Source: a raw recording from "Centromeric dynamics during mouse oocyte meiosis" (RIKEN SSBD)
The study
The collection holds confocal time-lapses of mouse oocytes in meiosis, made to follow SUMO, PIAS ligases, Sgo2 and PP2A at centromeres, and centromeric cohesion.

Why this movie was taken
It is one of several recordings of Sgo2-SunTag oocytes, apparently to follow Sgo2 over time in live cells. No drug or other treatment is stated; strain and expression method are not given. Left panel: fluorescence, with Sgo2-SunTag in green and H2B-mCherry (chromosomes) in magenta, a maximum projection of 10 planes 2.5 µm apart, so depth is lost and objects at different heights can overlap. Right panel: transmitted light, middle plane only. Scale 0.085 µm per pixel; the 30 µm field covers only part of an oocyte. 141 frames, about 2.1 min apart, 0 to 293.9 min from the first frame; the meiotic stage at the start is not recorded. Whole-field jumps are probably microscope re-centring. Images are smoothed, gamma 0.8, with fixed contrast; bleaching is uncorrected, so green dimming alone is not proof of Sgo2 loss. Two frames are missing and black.

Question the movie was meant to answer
Where is the Sgo2 signal relative to the chromosomes, and do its position and brightness change during the recording?

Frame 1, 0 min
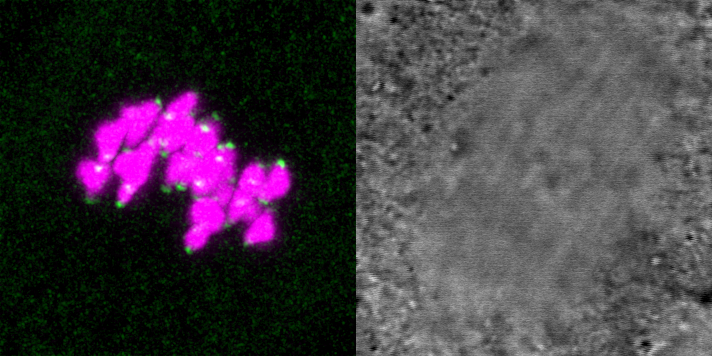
The chromosomes in this mouse oocyte are condensed and carry Sgo2 as small discrete foci, many at chromosome tips, as expected because mouse chromosomes are telocentric, with the centromere close to one end. In meiosis I each homologous pair forms a bivalent, held together by crossovers and by cohesin along the sister arms. From other work, separase cuts arm cohesin at anaphase I to free the homologs, while Sgo2 recruits PP2A to centromeres, keeping the cohesin subunit Rec8 dephosphorylated and uncut so that sisters stay paired until meiosis II. The recording asks whether Sgo2 stays at centromeres, and at what level, as the chromosomes move.

The chunky, elongated chromatin bodies form a loose, bent band with several at its edges pointing outward, so they are probably bivalents in prometaphase I, not yet tightly aligned. The frame alone cannot exclude another stage. Foci cap protruding ends on both sides of the band, which would fit homologous centromeres facing opposite poles; those overlying chromatin may lie above or below it in the projection. Around the chromosomes, transmitted light shows a broad, smooth zone bordered by granular cytoplasm and no nucleolus or clear nuclear rim, suggesting that the nuclear envelope has broken down and a spindle, itself unlabelled, excludes organelles there.

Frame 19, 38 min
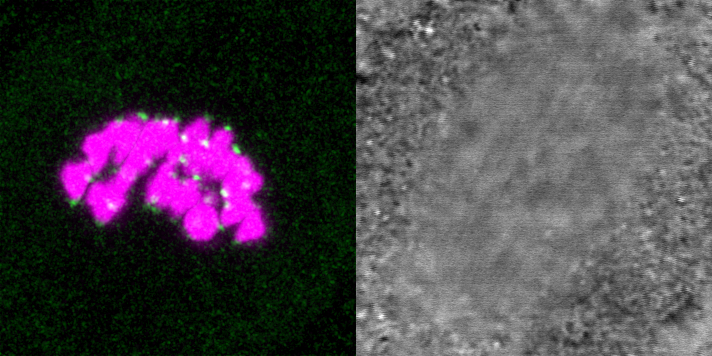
The bivalents keep repositioning without separating into two sets, which supports prometaphase I, and some are already pulled toward both poles. A thin bivalent about 9 µm long, with Sgo2 at its two ends, lies across the band at 10 min, and long bodies lie side by side in the same direction to 21 min. One body stands apart on one flank at 25 min and another on the opposite flank at 31–34 min, but neither is isolated at 38 min, when the offset band has become a more continuous arch with gaps inside. This to-and-fro probably reflects kinetochores gaining, losing and correcting microtubule attachments, with motor forces on the arms; in mouse oocytes, stable bi-orientation is known to take hours. Rotation of the spindle or of the whole oocyte could also change the projected shape. The arch may be part of a chromosome belt around the spindle seen at a tilt, but that is a guess.

Sgo2 remains in discrete foci at protruding tips and along the gaps, with no clear spread onto arms or sustained loss. It therefore stays at the presumed centromeres as they move, where it could keep protecting cohesin, though this movie does not show cohesin itself.

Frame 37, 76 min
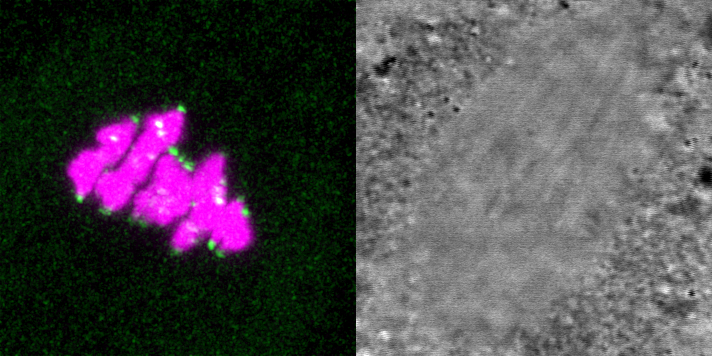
The bivalents stay under pole-directed pull without net congression, so the oocyte is probably in late prometaphase I. By about 50 min the arch has straightened into an oblique band. Several bivalents still lie side by side across it as elongated bodies, as some did in the first 20 min, with Sgo2 at their pole-facing tips. Faint streaks in the clear zone run parallel to these bodies, probably spindle fibres, which strengthens the earlier inference of a spindle. This geometry fits homologous kinetochores being pulled toward opposite poles while arm cohesion and crossovers resist. A turn of the spindle toward side view could contribute to the straightening.

Alignment remains incomplete: the chromosomes spread along the spindle axis widens from about 8.5 to 10 µm at 59–67 min, when bodies sit at different positions and Sgo2 foci lie inside the group, and by 76 min it is only back to where it was at 38 min. No two sets of homologs separate, so this is not anaphase. Sgo2 stays in tip foci without clear sustained loss, consistent with centromeric retention under the presumed tension.

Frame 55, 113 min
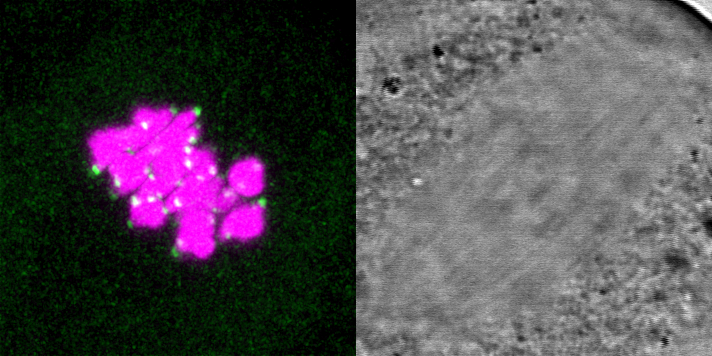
The oocyte is still in prometaphase I. Its bivalents are under pole-directed pull but have not settled into a stable plate. From 82 to 107 min many lie parallel to the spindle fibre streaks, with narrow gaps between them, yet they remain staggered along the axis, and the band shows no lasting narrowing. Attachments are probably still being corrected, although spindle rotation could also alter the projection.

At 113 min two bodies stand apart on one flank. The lower one has Sgo2 foci at opposite ends along the spindle axis, so it is probably a bivalent; this looks like local rearrangement, not the coordinated homolog separation of anaphase I. Sgo2 stays in discrete foci, without clear sustained dimming or spread onto arms.

The probable oocyte edge enters view beyond one end of the spindle, closer to the chromosomes. This may be early spindle migration toward the cortex, which precedes polar-body extrusion, but oocyte rolling could also explain it.

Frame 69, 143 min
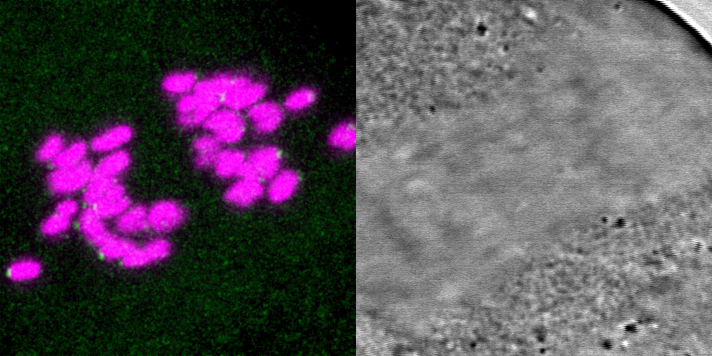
The oocyte enters anaphase I: its bivalents split and the homologs move to opposite poles, but not all at once. While the band is still together, a single body leaves toward the inner pole by 134 min and another toward the cortex by 136 min. By 141 min two stand poleward on each side, paired along the spindle axis, the farthest pair about 25 µm apart. Each is about the size of one separated homolog, so they are probably homologs of two bivalents that parted early, though univalents remain possible. The main mass thins and parts from 139 min, and by 143 min two sets lie roughly 13 µm apart in projection, one toward the cortex, as needed for polar-body extrusion. This rapid split fits APC/C activating separase, which cuts arm cohesin. Incomplete alignment beforehand fits other work in which misaligned bivalents do not stop the first division [PMC3898714].

Sgo2 marks the poleward tips of outliers, supporting centromere-led movement. Most foci persist to 139 min, then fall to less than half their contrast by 143 min while the diffuse signal holds steady, so bleaching is an unlikely cause; Sgo2 has probably left centromeres or been degraded, as endogenous Sgo2 is displaced at meiosis I exit [PMC12436617]. Its presence until separation began would suit protection of centromeric cohesin; whether sisters remain paired is unresolved here.

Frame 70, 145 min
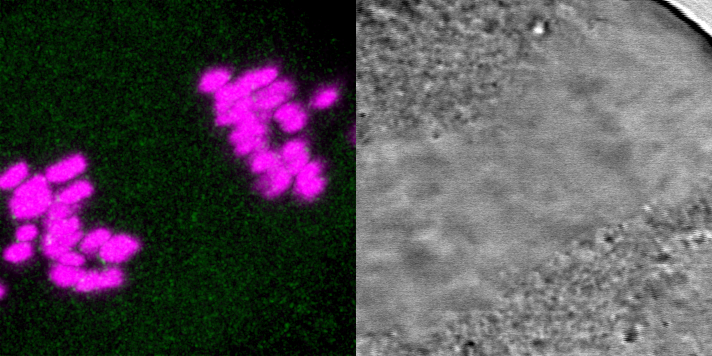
Anaphase I is now in its fast phase, with the two sets of homologs driven apart together. Their centres go from roughly 13 to 19 µm apart in projection within one frame interval, about 3 µm/min, while the oocyte edge barely moves, so this is not a field shift. The inner set appears to travel farther than the cortical one.

No chromosome remains in the middle of the spindle, which argues that arm cohesin was cut throughout and that no bivalent stayed linked. The farthest outlier on each side also moves outward and leaves the field, while a nearer cortical one stays ahead of its set, so the spindle itself is probably lengthening (anaphase B), although unlabelled poles prevent separating this from kinetochore-fibre shortening. The clear zone still spans the gap without a visible furrow, so cytokinesis is not yet evident.

Sgo2 is reduced to a few faint specks, even on chromosomes still in view. Its loss therefore continues or persists, by release, degradation or both; this need not mean that sister cohesion has ended.

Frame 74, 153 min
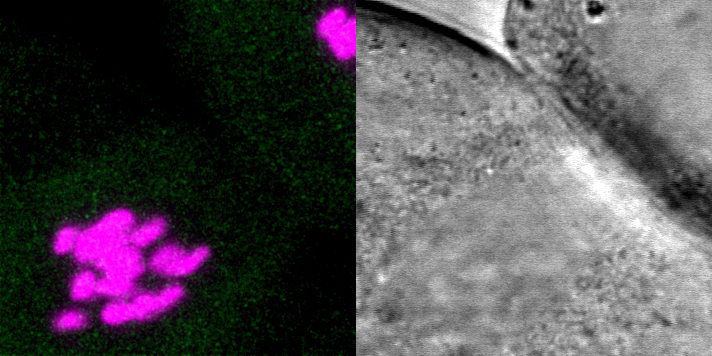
The oocyte begins extruding its first polar body. At 145 min the clear zone joins the homolog sets without a boundary; by 147 min a membrane line crosses it with a notch at one end, and by 149 min it appears as two parallel membranes. A spindle-positioned actomyosin ring probably drives this ingression. The cleft lies nearer the cortical set, as expected for asymmetric division, and supports the earlier inference of cortical spindle migration.

The sets move from about 19 to at least 23 µm apart by 147 min, then slow near 27 µm, a minimum because one set is cropped. In projection, gaps in the diffuse signal enter from both sides, but some signal still spans the cleft, so abscission is unproven.

The chromosomes retained in the oocyte stay condensed, as expected when oocytes pass into meiosis II without interphase. Distinct Sgo2 foci are almost gone by 149–153 min, though bright chromatin could mask weak ones; in other work, cohesin at this transition may rest on Sgo2 levels too low to detect [PMC12436617]. The diffuse signal persists, but a SunTag array is lit by a separately made fluorescent antibody fragment [PMC8450298], so this signal may include unbound reporter and does not show how much Sgo2 survives.

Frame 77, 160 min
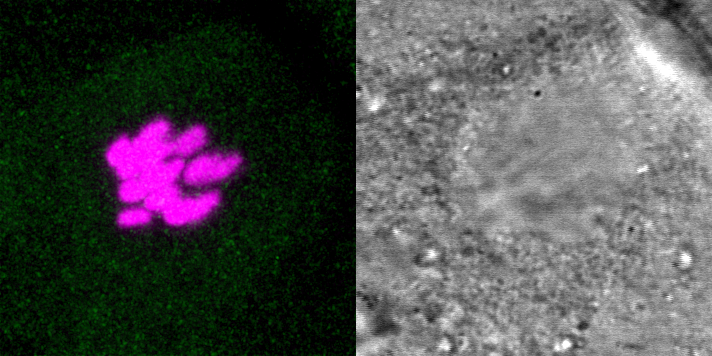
The chromosomes kept in the oocyte are gathering into a tighter group while staying condensed, which fits late anaphase or telophase I giving way to meiosis II without interphase. Bodies at the edge are drawn in, so the group shrinks modestly, from about 13.5 to 12 µm across its long dimension; some rotation could contribute. Several elongated bodies still point toward the cleft, as expected for arms trailing behind poleward centromeres. The group stays roughly 15–17 µm from the cleft, so fast separation has ended; the polar body leaves view because the field shifts.

The clear zone becomes rounder around the chromosomes, with granular cytoplasm closing in beside the cleft. Fine streaks persist, so the zone probably still holds microtubules of the anaphase spindle.

No clear centromeric Sgo2 foci are present, so no reloading is evident yet. The diffuse signal, which may include unbound reporter, is low along the cleft between oocyte and polar body, supporting continued partitioning, but abscission remains unproven.

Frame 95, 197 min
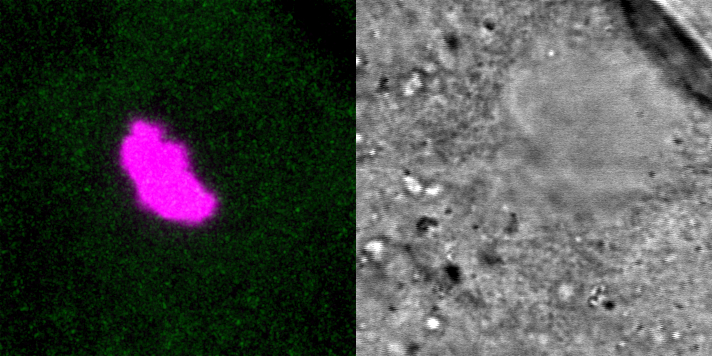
The chromosomes retained in the oocyte have clumped into one tight mass, so the oocyte is probably in telophase I or the short interval before prometaphase II. Most of this happens between 160 and 172 min: the arms trailing toward the cleft are drawn in and the gaps close. The mass then slims slightly into a bar about 10 by 6 µm, lying across the former spindle axis. In dividing somatic cells, falling Cdk1 activity makes chromosome surfaces cohere at exit; a similar change may act here, but Cdk1 is not shown. The outlines merge without visible swelling, so nothing suggests decondensation.

An edge-on metaphase II plate seems less likely, because the chromosomes lie at the inner margin of the clear zone, not its middle. The zone extends toward the cortex and its streaks fade, so it probably holds remains of the anaphase spindle.

No Sgo2 reloading is visible, although dense chromatin could hide weak foci; the diffuse signal is unchanged.

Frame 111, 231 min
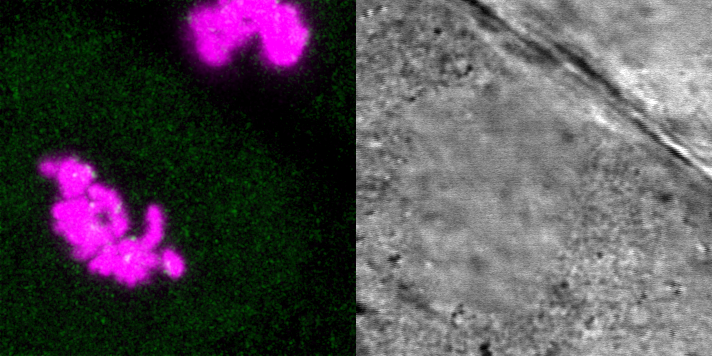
The oocyte is probably entering prometaphase II: its retained chromosomes lose their mutual adhesion, and Sgo2 returns to discrete foci. The mass changes little until about 214 min. By 220 min clefts open in it, and by 231 min separate condensed bodies, probably sister-chromatid dyads, spread over about 15 µm, up from about 11. Rising Cdk1 activity and a new spindle could drive this. The clear zone now extends inward around the chromosomes, suggesting meiosis II spindle assembly.

Faint Sgo2 foci appear at 220–225 min, some at the chromatin edge, and become more numerous by 231 min, probably at centromeres. Spreading may uncover some, but foci were almost absent from the looser chromosomes at 153–160 min, so real reloading is likely, from the diffuse pool, new synthesis or both.

A field shift brings condensed chromosomes beyond the cleft into view, probably the polar-body set. They also carry faint specks, so reloading may not be unique to the oocyte.

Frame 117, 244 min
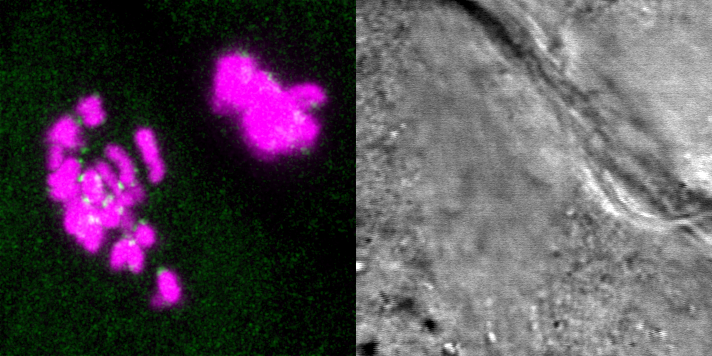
The oocyte is in early prometaphase II: its chromosomes have become distinct dyads and are scattering, while Sgo2 loads more strongly onto them. The set lengthens from about 15 to 19 µm in projection as clefts widen progressively. A rod-shaped dyad breaks free on the side toward the polar body by 239 min, and others detach at both ends. Microtubule capture and motor forces in a young, unaligned spindle probably drive this, helped by lost surface adhesion.

Sgo2 foci become clearer, and by 244 min many cluster inside the main group, with another on the inner tip of an outlying dyad. This supports real reloading and suggests that many centromeres face a forming spindle, where Sgo2 could again recruit PP2A.

The polar-body chromosomes stay clumped with only a few faint foci, so their dispersal lags. The two sets come nearer, from about 19 to 15 µm, and the cleft's profile changes; rolling probably contributes to this, and perhaps to the apparent spread.

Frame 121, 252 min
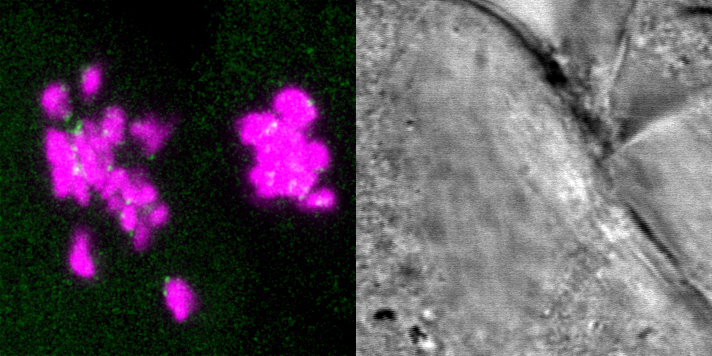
The oocyte remains in prometaphase II, its dyads still being pulled apart rather than lining up. The set now spans about 22 µm in projection, up from 19. On the side away from the polar body, a dyad still linked to the group at 250 min is free by 252 min, while the earlier outlier stays separate. Unbalanced, changing microtubule attachments in a young spindle probably drive this.

Some dyads now show their architecture. Near the polar body, a V-shaped one carries Sgo2 at its apex at 250–252 min, and the far outlier keeps Sgo2 at its group-facing tip. This fits sister arms released at anaphase I but still joined at centromeres, so protection probably worked, although overlapping chromosomes can mimic a V. Sgo2 persists without a clear further rise.

The polar-body chromosomes become more lobed and one small body juts out, so they are probably beginning to individualize. Continued rolling, suggested by the changing cleft, could exaggerate both changes.

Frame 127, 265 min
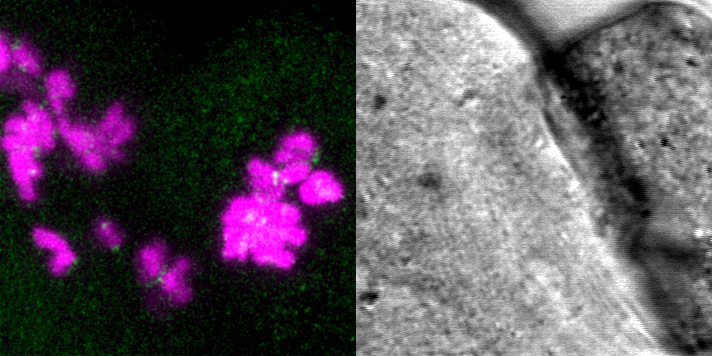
The oocyte is still in prometaphase II, with its dyads dispersing further instead of congressing to a plate. Between 256 and 260 min the end of the group nearest the polar body breaks up, freeing two small bodies, and the set now spans at least 24 µm, one end being cropped. No bipolar order is visible, so the young spindle is probably poorly organized or its attachments unbalanced.

Several dyads carry Sgo2 at a tip or junction, clearest at 256–258 min. The far outlier looks V-shaped by 260–262 min, again fitting sisters joined at the centromere; the two-lobed body at 265 min may be two dyads overlapping. Sgo2 shows no sustained change beyond possible depth effects.

The polar-body chromosomes now individualize: one separates from 254 min and several are distinct by 265 min, with clearer Sgo2 foci. Both sets therefore re-enter an M-phase-like state, the polar body later.

Granular cytoplasm replaces the clear zone and some dyads blur, so rolling probably contributes to the spread.

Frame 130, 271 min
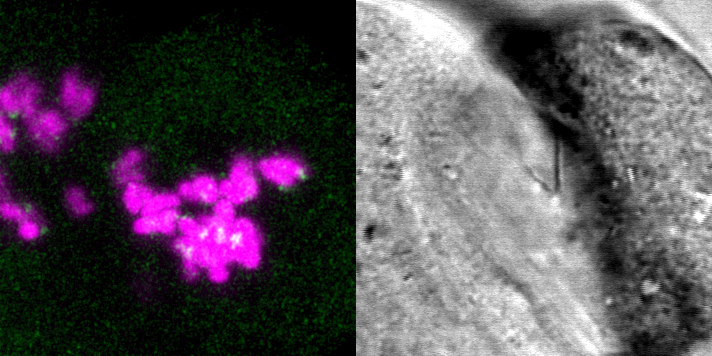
The polar-body chromosomes are breaking up into individual chromosomes and probably entering their own prometaphase-like state. At 265 min the set still has a compact core about 7 µm wide. The core becomes knobbly at 267 min, bodies part at its margins by 269 min, and by 271 min a chain of condensed chromosomes extends toward the oocyte's set. Some of that chain could belong to the oocyte, because a faint two-lobed body between them resolves differently from 267 min, which fits two overlapping dyads.

Sgo2 sharpens in this set. Several bright foci appear within the core by 271 min, and the outermost chromosome carries Sgo2 at its outward tip from 269 min. Continued centromeric loading is likely, although loosening chromatin and changed depth could also expose foci.

A smooth zone bounded by a faint curved outline appears beside the cleft and underlies much of this set in projection. It is probably the polar body's own organelle-poor region, turning into view over the oocyte as the cells roll.

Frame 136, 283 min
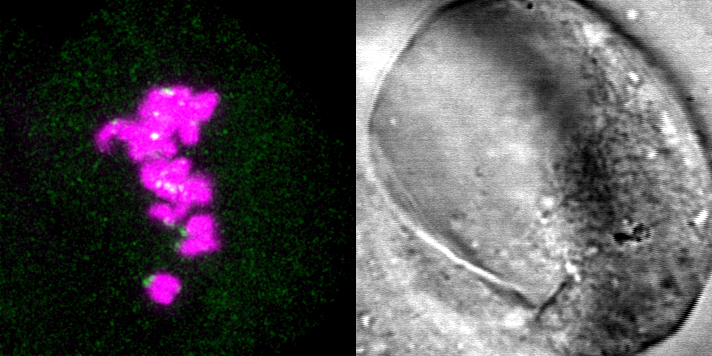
The later-dispersing chromosomes lie in a separate, smaller cell, almost certainly the first polar body. As the cells roll and the field shifts, a rounded outline about 28 µm wide encloses this set, with a cleft against the neighbouring cell. That is large for a mouse polar body. The other set, presumably the oocyte's, dims and leaves view by 281 min, probably through depth and displacement.

Inside the polar body, the compact core opens into an arc and the end chromosome breaks free by 275 min, and the set becomes a knobbly column about 18 µm long. Microtubule forces in a disordered spindle could do this, but cell rotation contributes: the set's long axis turns by about 70° between 275 and 283 min, and the free chromosome's Sgo2 tip turns along with the group. No plate forms.

Sgo2 remains in discrete foci without sustained change. At 283 min a two-lobed body carries foci at its junction, fitting sisters still joined at centromeres, so Sgo2 reloading is not confined to the oocyte.

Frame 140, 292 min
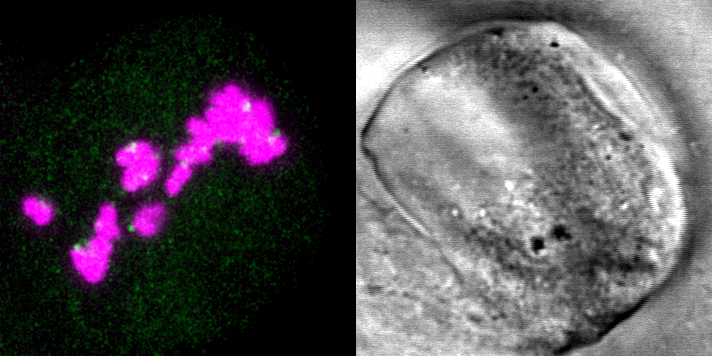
The presumed polar body's chromosomes keep dispersing, with no plate and no separation into two sister sets. The column lengthens from about 18 to at least 22 µm. Core bodies loosen from 286 min, and at 290–292 min gaps leave several dyads or small clusters isolated. The column also tilts by roughly 45° or more as the cytoplasm's granules rearrange, so cell rolling contributes. New gaps and changed neighbours suggest real movement too, probably by microtubules in a poorly organized spindle.

Dyad architecture is now clearer. At 286 min a curved dyad near the main group and a V-shaped one lower in the chain carry Sgo2 at their apices. At 288–290 min some bodies lie in parallel, with Sgo2 where opposing arms meet, but this local order is gone by 292 min. Both forms fit sister centromeres still joined, strengthening the case for protection through meiosis I.

Sgo2 remains in discrete foci. Fewer show within the core than at 283 min, but overlap and depth could explain that.

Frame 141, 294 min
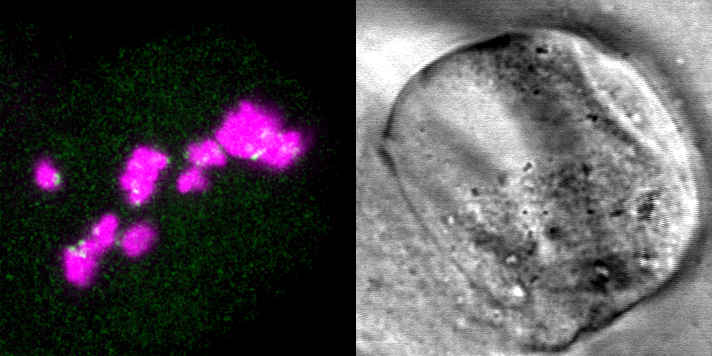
The polar-body chromosomes end the recording in a disordered, prometaphase II-like state, with no plate and no sister separation. The narrow chain beside the main group has broken up: a small cluster and a smaller body now stand clear of the core, probably moved by microtubules. Much of the other movement looks like rotation, since the far outlier and the core shift about 1.5–3 µm in opposite directions, the lower bodies shift sideways and cytoplasmic granules rearrange.

Sgo2 stays in discrete foci. Several gather at the junction of the lowest body, the outlier carries them on its group-facing edge, and more show along the core's margin than at 292 min, so their earlier scarcity was probably overlap or depth.

Over the whole movie, Sgo2 therefore marks presumed centromeres until anaphase I, largely disappears from them as homologs separate, then reloads in both oocyte and polar body, where sisters probably remain paired.

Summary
Bivalents in meiosis I are held together by arm cohesin and crossovers. From other work, Sgo2 recruits PP2A to centromeres and shields the cohesin there from separase. From 0 to about 132 min, the oocyte's bivalents moved through prometaphase I, some already stretched toward both poles by 10 min but never settling into a stable plate, while Sgo2 stayed in tip foci. Single chromosomes left the band first, at 134–136 min; the rest separated rapidly between 139 and 145 min, as expected when separase cuts arm cohesin, and Sgo2 foci fell to background by about 149 min. A cleft formed at 147–149 min as the first polar body was extruded. The oocyte's chromosomes stayed condensed, clumped by 172 min, then loosened from about 220 min as Sgo2 foci returned. Its dyads scattered in a probable prometaphase II. Chromosomes in the presumed polar body dispersed later, also carrying Sgo2. Apparent V-shaped dyads with Sgo2 at the apex suggest sisters remained joined. Neither cell showed a plate or sister separation by 294 min, but the oocyte left view by 281 min, only an hour after its foci returned; two sibling oocytes took about one to two hours to gather their chromosomes. Cell rolling exaggerated some movements.

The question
The movie answers this partly: clearly for pattern, less so for amount. Sgo2 forms foci at chromosome tips, presumably centromeres (0 min), and later at dyad tips or junctions (250–265, 283–294 min), without evident spread onto arms. Foci show little sustained change until about 132 min, dim mostly after 139 min to less than half their contrast by 143 min, are almost absent from 149 to 218 min, and return from 220 to 244 min. The diffuse signal does not fall with them, so bleaching cannot explain the loss or the recovery. Three sibling oocytes also lose foci as homologs separate and regain them roughly 70–90 min later, matching reports that endogenous Sgo2 is displaced at meiosis I exit and recruited again for metaphase II [PMC12436617]. Depth, masking by the dense clump at 172–214 min, and the lack of a centromere marker prevent measuring residual Sgo2. Release cannot be separated from degradation, because the diffuse signal may include unbound SunTag reporter. Cohesin and PP2A are not shown, so protection is inferred.

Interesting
1. The presumed polar body, about 28 µm wide, disperses condensed chromosomes after the oocyte does and carries Sgo2 foci, clear by 265–271 min; it was out of view before 225 min, so when they returned is unknown. Inherited M-phase factors may support a delayed meiosis II-like state. I am fairly confident of the behaviour, less of the cause. Cdk1 sensors, tubulin imaging and unlabelled controls would test it, and show whether its large size is normal.

2. Retained chromosomes clump for roughly 45 min between divisions, while Sgo2 foci are not visible, and the siblings do the same. Lower Cdk1 activity may make their surfaces cohere and limit Sgo2 binding. The clumping is clear; the link is speculative. Combine a Cdk1 sensor with Ki-67 perturbation, and track Sgo2 with a centromere marker.

3. Anaphase I begins from a staggered band, with single bodies leaving from 134 min and two on each side by 141 min, ahead of the rest; two siblings showed no such leaders. Their pairing along the spindle axis favours early-separating homologs over univalents. Confidence is good that they are real, moderate about their identity. Faster three-dimensional kinetochore tracking, Mad2 imaging and chromosome counts would distinguish them.

